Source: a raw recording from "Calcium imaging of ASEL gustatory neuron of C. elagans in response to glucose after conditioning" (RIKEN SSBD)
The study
Adult C. elegans expressing the FRET calcium indicator YC2.60 in the taste neuron ASEL were fed overnight on NaCl-free plates with 100 mM glucose (conditioned) or without glucose (naive). Each was then held in a microfluidic device and imaged while glucose at the nose was stepped down and back up. Groups are naive wild type, conditioned wild type and conditioned unc-13(e51), a mutant defective in synaptic transmission.

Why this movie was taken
It is one of several recordings of the control group, naive wild type. Three panels show the same field of the head: CFP (left), YFP (middle), YFP/CFP ratio (right; blue 1.1 or less to red 2.2 or more, higher meaning more calcium; brightness follows total fluorescence). 241 frames, about 0.544 s apart, 0 to about 131 s; 0.4 µm per pixel. Glucose is 15 mM, 0 mM from about frame 101 (54 s), and 15 mM again from about frame 201 (109 s); switch frames are inferred from the protocol. Images are background-subtracted and smoothed, with no motion, bleaching or bleed-through correction. Colour at dim edges or in autofluorescent tissue is not a calcium readout; movement and focus also change brightness.

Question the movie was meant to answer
Does the YFP/CFP ratio in ASEL of a naive wild-type worm change when glucose is removed or returned, and if so, in which direction and when?

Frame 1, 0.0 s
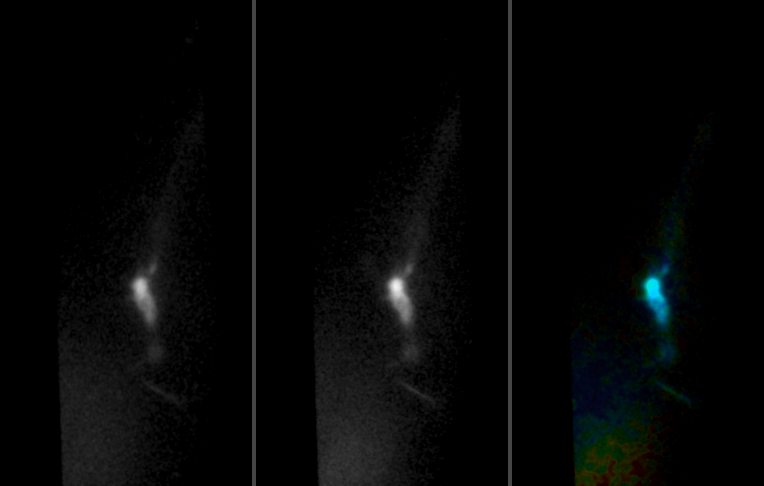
ASEL, the left member of the ASE pair of taste neurons, samples chemicals through a ciliated dendrite ending at the nose and passes its output through an axon in the nerve ring. From other work, ASEL is an ON cell for salt: rising Na+ engages the receptor guanylyl cyclase GCY-14, cGMP opens TAX-2/TAX-4 channels in the cilium, and the depolarisation recruits voltage-gated calcium channels, including L-type EGL-19, in dendrite, cell body and axon (PMC6401061). Whether glucose reaches this pathway, directly or through other neurons, is less obvious. YC2.60 binds calcium with high affinity (PMC4264150) and folds its CFP and YFP closer, so a true rise should dim CFP while brightening YFP. The experiment will remove and restore glucose for a worm with no glucose conditioning, giving the baseline against which learned responses are judged.

Now the neuron sits in steady 15 mM glucose. Its brightest part, probably the cell body, gives a fairly uniform ratio in the lower part of the scale, roughly 1.3 to 1.4, consistent with low resting calcium, although one frame cannot show stability. A short stretch of process, probably dendrite, leaves toward the tapering nose. The dimmer extension and round spot behind are less certain, and the higher ratio in the broad tissue farther back is probably gut autofluorescence, not calcium.

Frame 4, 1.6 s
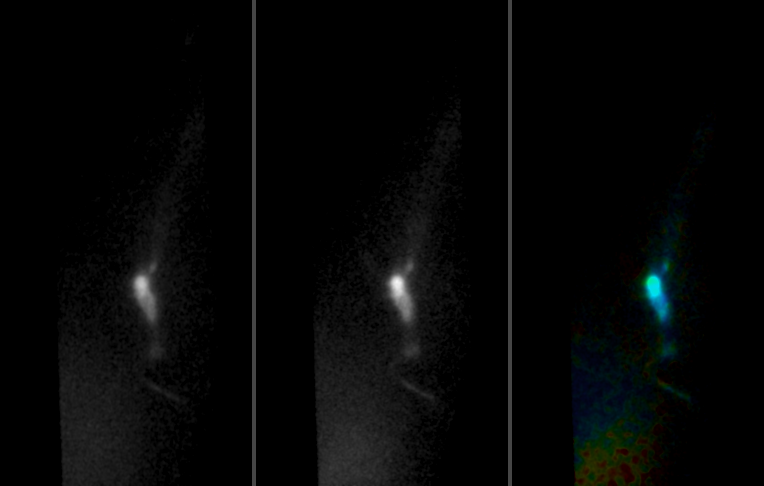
ASEL stays close to its resting calcium level over these 1.6 s, as expected while glucose at the nose is constant. The ratio rises slightly in the rounded front part of the bright region, probably the cell body, perhaps by 0.1 or less. The narrower part behind it holds steady or dips a little, so the ratio is now less uniform along the neuron than in the first frame.

A small spontaneous calcium fluctuation is possible, since C. elegans neurons can fluctuate without a stimulus. But I see no clear dimming of CFP with brightening of YFP, and the neuron shifts slightly between frames. A small tilt or focus change, or a slight mismatch between the two channels, could produce opposite drifts at the two ends. I would treat this as baseline variation: a glucose response must be clearly larger and timed to a switch.

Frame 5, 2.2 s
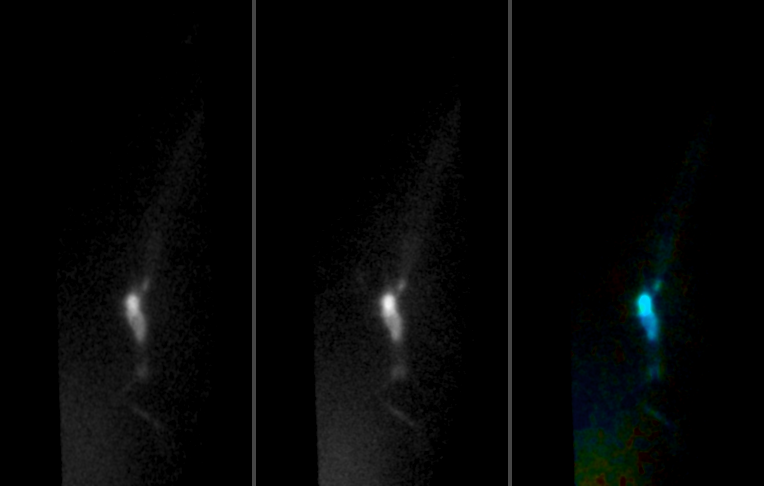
The worm moves while ASEL stays near its resting calcium level. ASEL's cell body, its process and the thin fibre behind it all shift backward and slightly sideways together, and the gut signal retreats with them. This is therefore movement of the head tissue as a whole, probably body-wall muscle contraction drawing the loosely held head back, rather than any change in the neuron's own shape.

The slightly raised ratio at the front of the cell body falls back toward its starting value, and the highest patch now lies at the rear edge of that rounded part instead of at its tip. A patch that changes place within half a second as the animal moves points to motion or imperfect CFP/YFP overlap. YC2.60 also releases calcium fairly slowly, so a real transient would probably fade more gradually. This weakens the idea of a spontaneous calcium fluctuation. With glucose still at 15 mM, ratio changes of about 0.1 remain within baseline variation.

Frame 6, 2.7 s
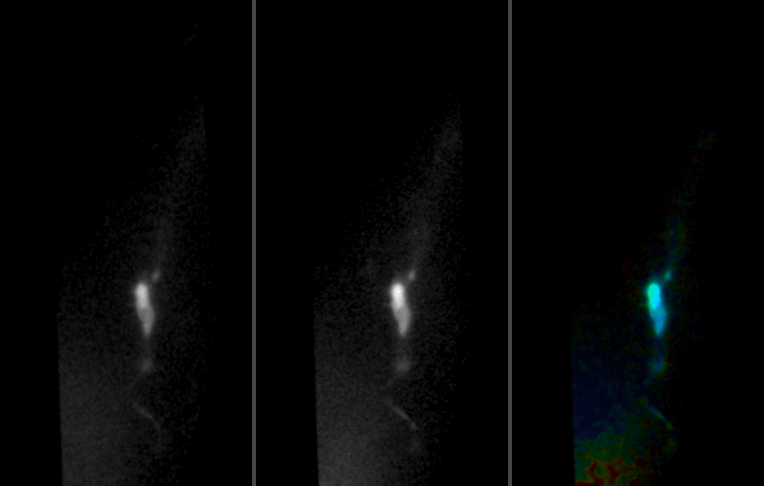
The head swings sideways to where it was and moves part of the way forward again, while ASEL stays close to resting calcium in unchanged 15 mM glucose. The cell body regains rather less than half of its backward retreat, the round spot behind it less, and the thin fibre farther back hardly moves along the body axis. The tissue is therefore stretching or bending locally, probably through body-wall muscle, rather than sliding as one block.

ASEL's ratio changes very little, by about 0.03 in the rounded front part and in the narrower rear. CFP is slightly dimmer but YFP does not brighten, so the opposite changes expected of a calcium rise are not established. The highest values lie along one flank of the cell body, which favours channel mismatch or tilt during movement, although the very start of a small spontaneous calcium rise is still possible. That the pattern shifts again as the head moves fits the motion explanation, and no glucose response can be inferred before the switch.

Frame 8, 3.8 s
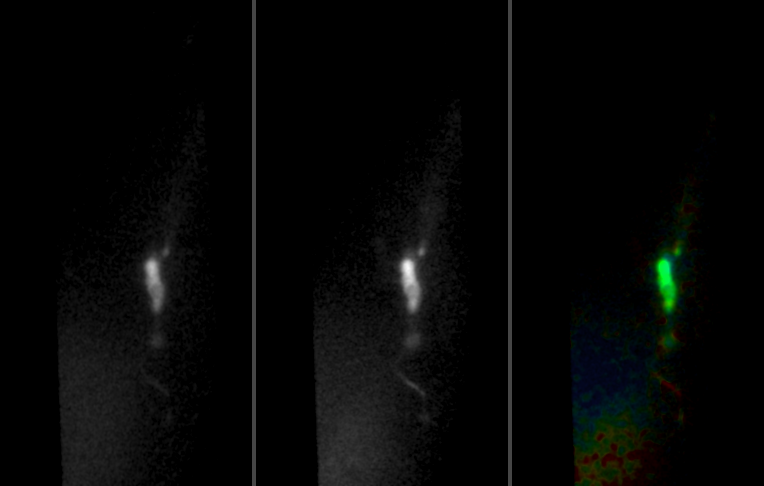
ASEL's calcium probably rises spontaneously here, while glucose is still 15 mM and about 50 s before the first switch. The ratio in the bright cell body climbs from about 1.4 to roughly 1.6, and to about 1.7 at its rear tip. At 3.3 s the rise shows mainly in the rounded front part and the rear tip, and half a second later it covers the whole body, the short process and the round spot. The thin fibre farther back is still low at 3.3 s but jumps above 2 by 3.8 s, the largest change anywhere, though its dimness makes its value unreliable. If it is an ASEL neurite, probably axon, depolarisation may be opening voltage-gated calcium channels along the cell almost at once.

The head also thrusts forward, but channel mismatch should favour one edge, whereas the cell changes throughout and most tissue beside it keeps its low ratio. CFP dims in body and fibre while YFP holds in the body and brightens in the fibre, as FRET predicts. The trigger is unknown; mechanical or motor-related input during the head movement cannot be excluded.

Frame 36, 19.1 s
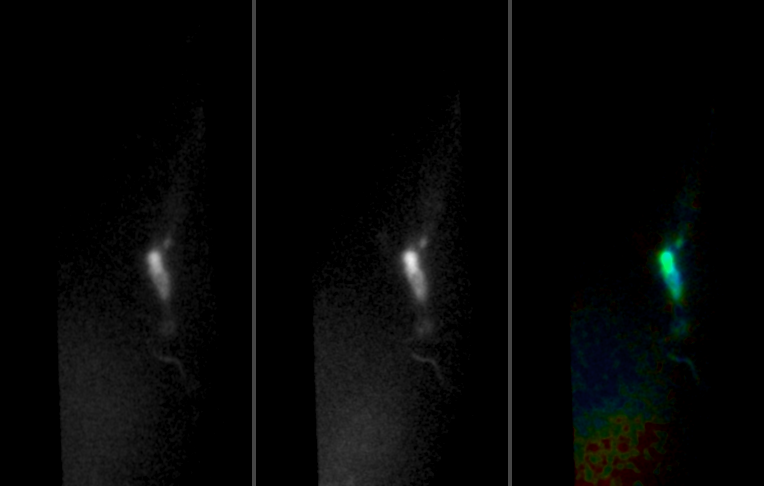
ASEL completes a spontaneous calcium transient and returns most of the way to rest, all in unchanged 15 mM glucose. The rear of the cell body peaks first, near 1.8 at about 5 s, with its tip higher still. The rounded front peaks lower, near 1.7 to 1.75, at about 6 to 6.6 s, then falls over the next ten seconds or so, ending at roughly 1.5 in front and 1.4 behind. CFP is dim near the peak and then partly recovers while YFP stays level, and the ratio keeps falling while the head moves little. That supports a calcium change over motion.

The round spot and thin fibre read at or above the top of the scale from about 5 to 7.6 s. The fibre is still near 1.9 at 11.5 s and ends near 1.4. Peaking with or ahead of the body and sharing its decay supports its being an ASEL neurite, probably axon, although it is too dim to measure well. Once calcium channels close, pumps and intracellular stores probably clear calcium, with YC2.60's slow release stretching the decay. The narrower rear both peaks and recovers sooner, its rise halved by about 11 s against 16 s in front, as expected if a smaller volume fills and clears faster. Since ASEL can rise by 0.3 or more unprompted, a glucose response will need clear timing to a switch.

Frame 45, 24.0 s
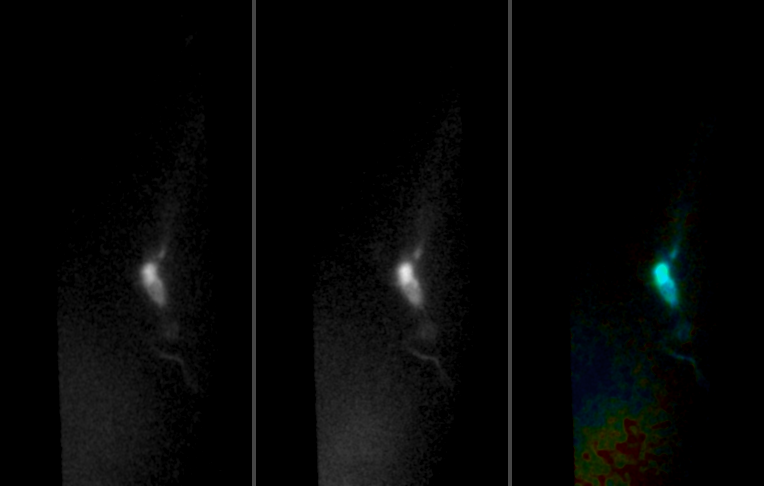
ASEL is near the end of its recovery from the spontaneous calcium transient, still in unchanged 15 mM glucose. The ratio in the rounded front of the cell body eases from about 1.5 to just above 1.4, mostly by about 21 to 22 s, then changes little. CFP brightens by about 5% while YFP stays level, so the fall is a FRET change and not YFP bleaching. The narrower rear was already near 1.4 and barely changes, so the cell is now nearly uniform. The front catching up with the rear fits slower calcium clearance in the larger volume, although unequal focus or thickness could contribute. Pumps are probably removing the last excess calcium, while YC2.60's slow release lengthens the tail.

The cell body also retreats and tilts as the fibre behind it stays nearly in place, so the head tissue is shortening or bending locally, probably through muscle contraction. The ratio does not jump with this movement. About 30 s before glucose removal the cell is approaching a usable baseline, provided no further spontaneous rise intervenes.

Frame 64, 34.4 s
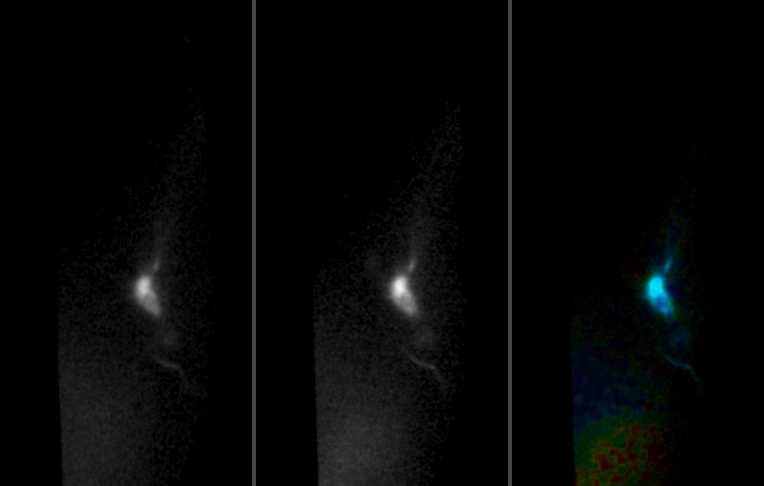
ASEL's calcium drifts a little lower in constant 15 mM glucose, with no new transient. The ratio holds just above 1.4 in the rounded front of the cell body until about 29 s, with only a slight wobble. It then eases to a little under 1.4 by 31 to 32 s and stays there, while the narrower rear settles slightly lower, near 1.3. Fewer open voltage-gated channels, with pumps still clearing calcium, could explain the decline.

The fall is only about 0.05, but CFP brightens by several per cent while YFP holds level. That is the change expected as calcium leaves the indicator, and it argues against faster YFP bleaching as the cause, although focus could contribute. The cell body and its process also retreat again, more than the fibre behind them, probably as head muscle shortens the tissue, but the ratio fall comes before the last retreat. About 20 s before glucose removal, the cell is quiet but its baseline has only just flattened, so a slow decline after the switch would be weak evidence of a response.

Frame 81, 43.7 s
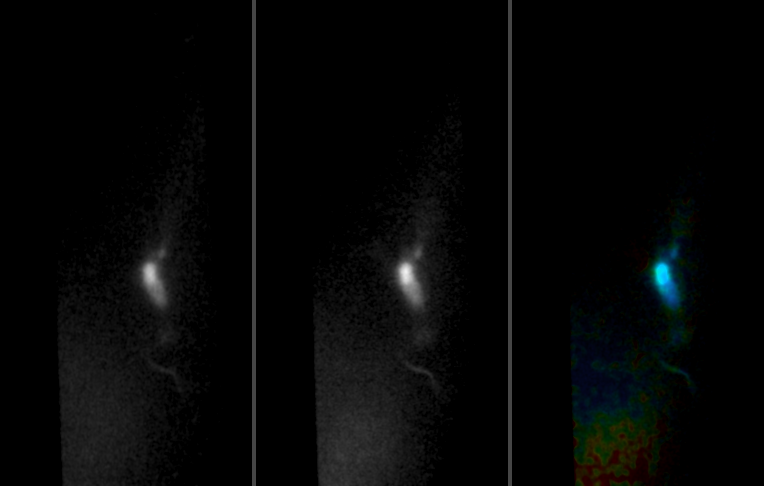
ASEL stays quiet at a low resting calcium level in constant 15 mM glucose, probably with calcium leak balanced by pumping. The ratio in the rounded front of the cell body stays near 1.35, with a slight dip around 40 s and a brief recovery around 42 s, both too small to count as events. The narrower rear remains slightly lower, near 1.3. The earlier downward drift has largely stopped, which fits the cell reaching its resting level and weakens steady YFP bleaching as the main cause, although slow bleaching could still be hidden in the flicker.

The cell body moves forward, mostly after about 39 s, and looks longer and narrower, while the fibre behind it stays nearly in place or slips back slightly. The tissue between them is therefore lengthening or tilting, probably as head muscle relaxes. This movement brings no sustained ratio change. About 10 s before glucose removal, ASEL offers a fairly flat baseline, though another spontaneous rise could still coincide with the switch.

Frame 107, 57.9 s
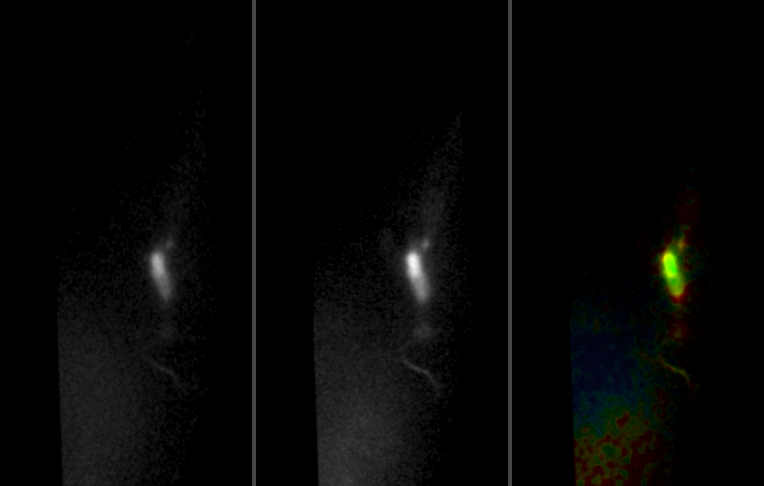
ASEL's calcium rises sharply just as glucose is removed, as expected if this naive neuron responds to the downstep. The cell body stays near 1.3 to 1.35 through 54.6 s, steps to about 1.5 at 55.1 s, reaches about 1.6 by 55.7 s and about 1.8 by 57.9 s, so the rise slows after its first steep phase. CFP dims by about a fifth while YFP brightens by about a tenth, and the first two seconds of the rise come with almost no head movement, supporting a true FRET change. The neighbouring tissue keeps its low ratio.

Depolarisation probably opens voltage-gated calcium channels along the whole cell at once. The short process, round spot and thin fibre all step up in the same frame as the cell body, and the rear tip leads, already near 1.8 at 55.7 s. A rise on glucose removal is opposite in sign to ASEL's known response to salt increase, so glucose may act through another pathway or other neurons. Onset within about half a second of the inferred switch makes coincidence less likely. However, the earlier spontaneous transient reached nearly this level, and a flow or osmotic effect remains possible.

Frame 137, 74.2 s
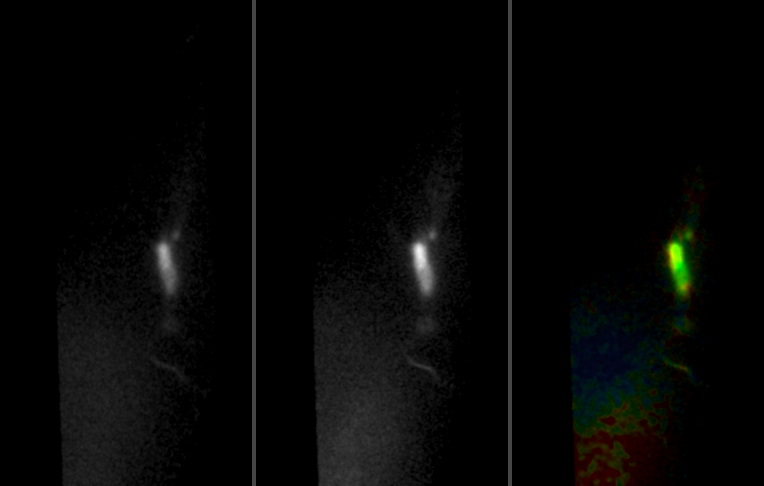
ASEL keeps its calcium high after glucose removal, holding a plateau before it declines slowly. The rounded front of the cell body climbs to about 1.9 by 59.5 s and stays at 1.85 to 1.9 until about 68 s, with CFP dim throughout, then eases to about 1.8 by 74.2 s. The narrower rear falls first, to around 1.75 by 63 s and 1.7 by 69 s. The thin fibre also drops from its high values, losing about half of its rise by 74.2 s, though it is noisy.

The spontaneous transient had lost most of its rise within about 12 s of its peak, whereas here the front still keeps about four-fifths of its rise some 14 s after first reaching 1.9. YC2.60's slow release alone therefore cannot easily explain the plateau. Continued depolarisation probably keeps some voltage-gated channels open, with partial adaptation or channel inactivation bringing calcium down from the peak. Persistence in zero glucose strengthens a link to the downstep, but one recording cannot exclude a longer spontaneous event, or show whether ASEL senses glucose itself or receives input from other neurons.

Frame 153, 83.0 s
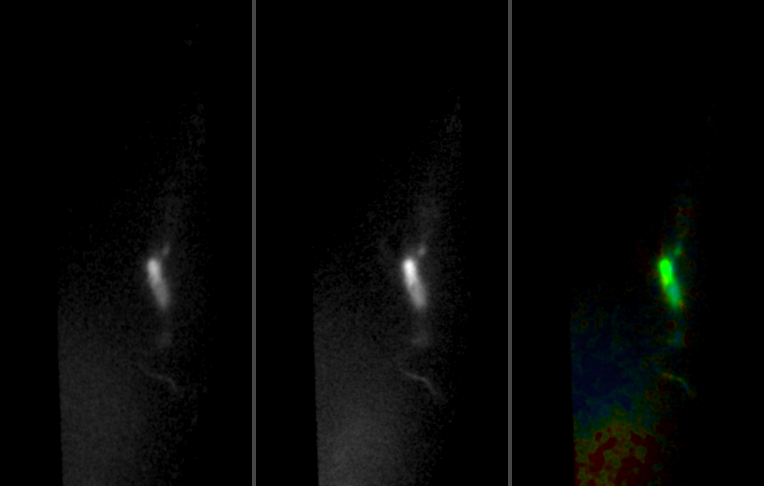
ASEL's calcium continues to fall slowly in zero glucose but stays well above its level before the downstep. The rounded front of the cell body eases from about 1.8 to roughly 1.65, most of the drop coming by 77 s, with only flicker until a further small decline near the end. The middle and rear of the narrower part fall to about 1.55, while the extreme rear tip stays somewhat higher for most of this time.

Over 20 s after its peak, the front still holds more than half of its rise, which strengthens the case for continued calcium entry. Partial channel inactivation or a fading input probably lets pumps gradually gain on that entry. The rear again leads the fall, as after the spontaneous transient, consistent with faster clearance from a narrower volume.

The cell body and fibre retreat together mainly after 81.3 s, so head movement cannot explain the earlier decline. Since the peak, CFP has brightened slightly while YFP has dimmed, as falling calcium predicts, although the CFP gain within these nine seconds is small and some YFP bleaching may contribute.

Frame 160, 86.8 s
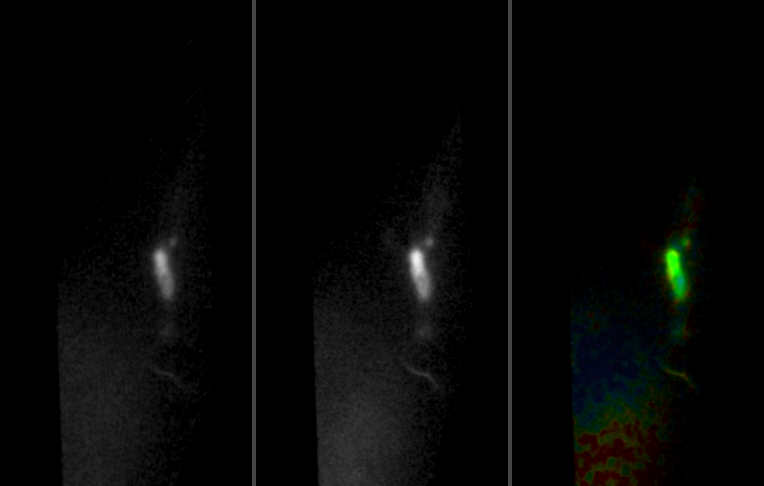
ASEL holds its calcium raised in zero glucose, and the slow decline pauses over these four seconds. The rounded front of the cell body stays near 1.65 to 1.7. The narrower part behind it rises from about 1.5 to roughly 1.6 between 84.1 and 86.2 s, then turns patchy again, so the cell becomes briefly more uniform. Calcium entry and pumping are probably close to balance, and a small fluctuation in depolarisation could lift the rear, whose smaller volume would respond sooner.

The rear gain is only about 0.1, however, and CFP and YFP show no clear opposite changes. Part of it precedes the main forward shift of the cell body after 85.2 s, but the later part coincides with that shift, so tilt or channel mismatch could contribute. The fibre moves less than the body, again suggesting local bending or lengthening of the head, and its ratio only flickers. A pause this short does not show that the decline has ended, but it argues against steady YFP bleaching as its only cause.

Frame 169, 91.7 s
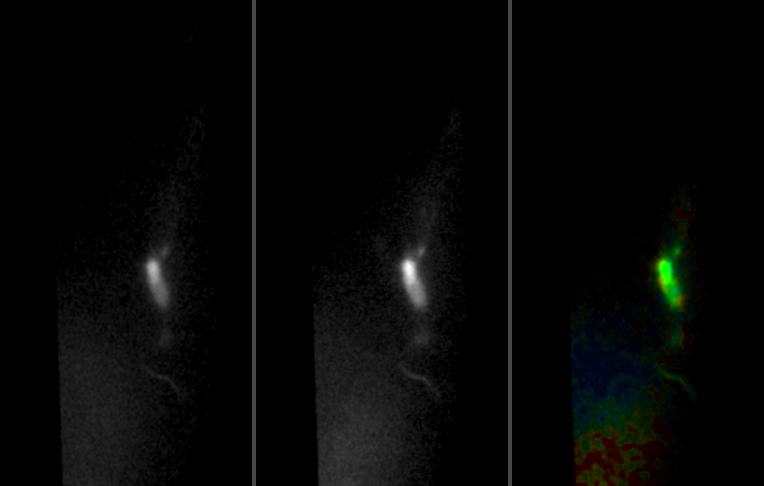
ASEL stays well above its resting calcium level in zero glucose, but the brief gain in its rear part is not sustained. The rounded front of the cell body slips from about 1.7 to 1.65 by 89 to 90 s and then holds, while the narrower rear slips to about 1.55 by 89.5 to 90.1 s. The earlier rear rise was therefore a small fluctuation or tilt, not renewed activation. The thin fibre also falls, from about 1.8 to roughly 1.6 from 89.5 s onward. If it is ASEL's axon, its calcium entry is probably fading too, although it is too dim for a firm value.

The cell body and fibre retreat together, mainly between 87 and 89.5 s, probably as muscle draws the head back, and the cell body then shifts sideways with little further retreat. Higher values appear at 91.7 s along one flank and at the rear tip with this shift, so channel mismatch is likelier than a calcium rise, although a small fluctuation is possible. More than 30 s after the peak, the front's persistence still favours a maintained response to glucose removal.

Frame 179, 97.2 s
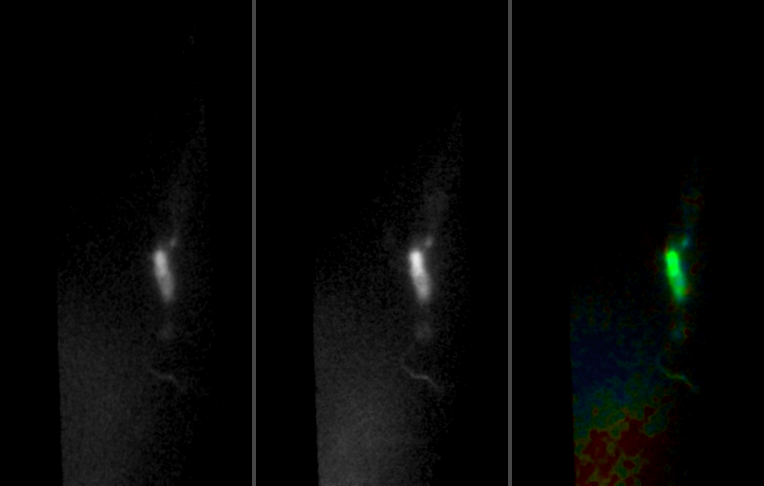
ASEL's calcium resumes its slow decline in zero glucose, now about 12 s before glucose should return. The rounded front of the cell body holds near 1.65 to 1.7 until 93.3 s, then eases to about 1.6 by 97.2 s. The narrower rear briefly reads higher as the head moves, then settles near 1.5 from 95.5 s, and the short process also drops. Calcium entry is probably weakening through adaptation, channel inactivation or a fading input, letting pumps gain, with the thinner parts again ahead of the front.

The cell body moves forward as the fibre behind it bends but stays nearly in place, so the tissue between them lengthens or tilts. The high flank seen at 91.7 s fades during this shift, which supports channel mismatch. The lower ratio persists across neighbouring frames, but CFP does not clearly brighten, so bleaching or focus could contribute. About half of the front's rise remains, so any effect of returning glucose must be judged against an already falling signal.

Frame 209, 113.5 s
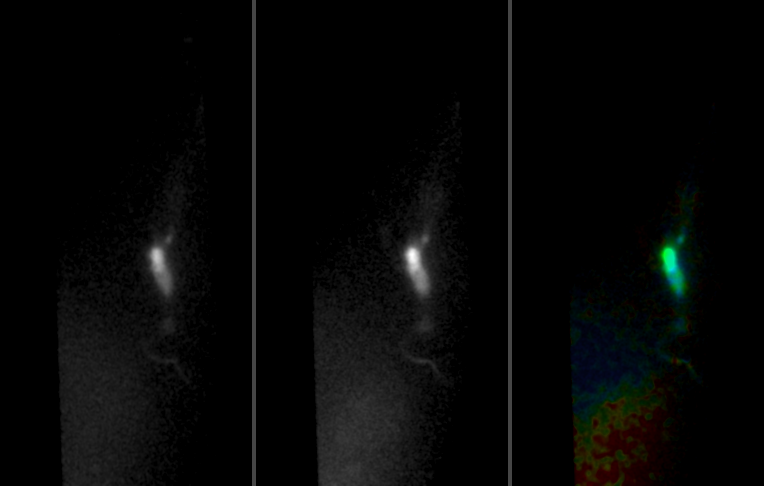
ASEL's calcium dips, recovers and then falls again, and only the last fall follows the inferred return of glucose at about 109 s. Still in zero glucose, the rounded front of the cell body drops from about 1.6 to 1.5 by 102 to 104 s, then climbs back to about 1.65 by 108.6 s. The narrower rear and thin fibre also rise, so depolarisation and calcium entry probably fluctuate along the cell. The 97.2 s decline was therefore not a steady slide toward rest.

After the switch, the front begins to fall within a second, to about 1.5 by 113.5 s, and the rear to about 1.4 to 1.45, while the fibre falls too. CFP brightens by about 8% while YFP holds, so this is a real fall in calcium and not YFP bleaching. The direction fits an opposite response to glucose return, with less calcium entry letting pumps gain. However, the front's drop is only slightly larger and faster than the one before the switch, which came with no change in glucose. The cell remains above its roughly 1.35 baseline, so a response to glucose return is suggested but not established.

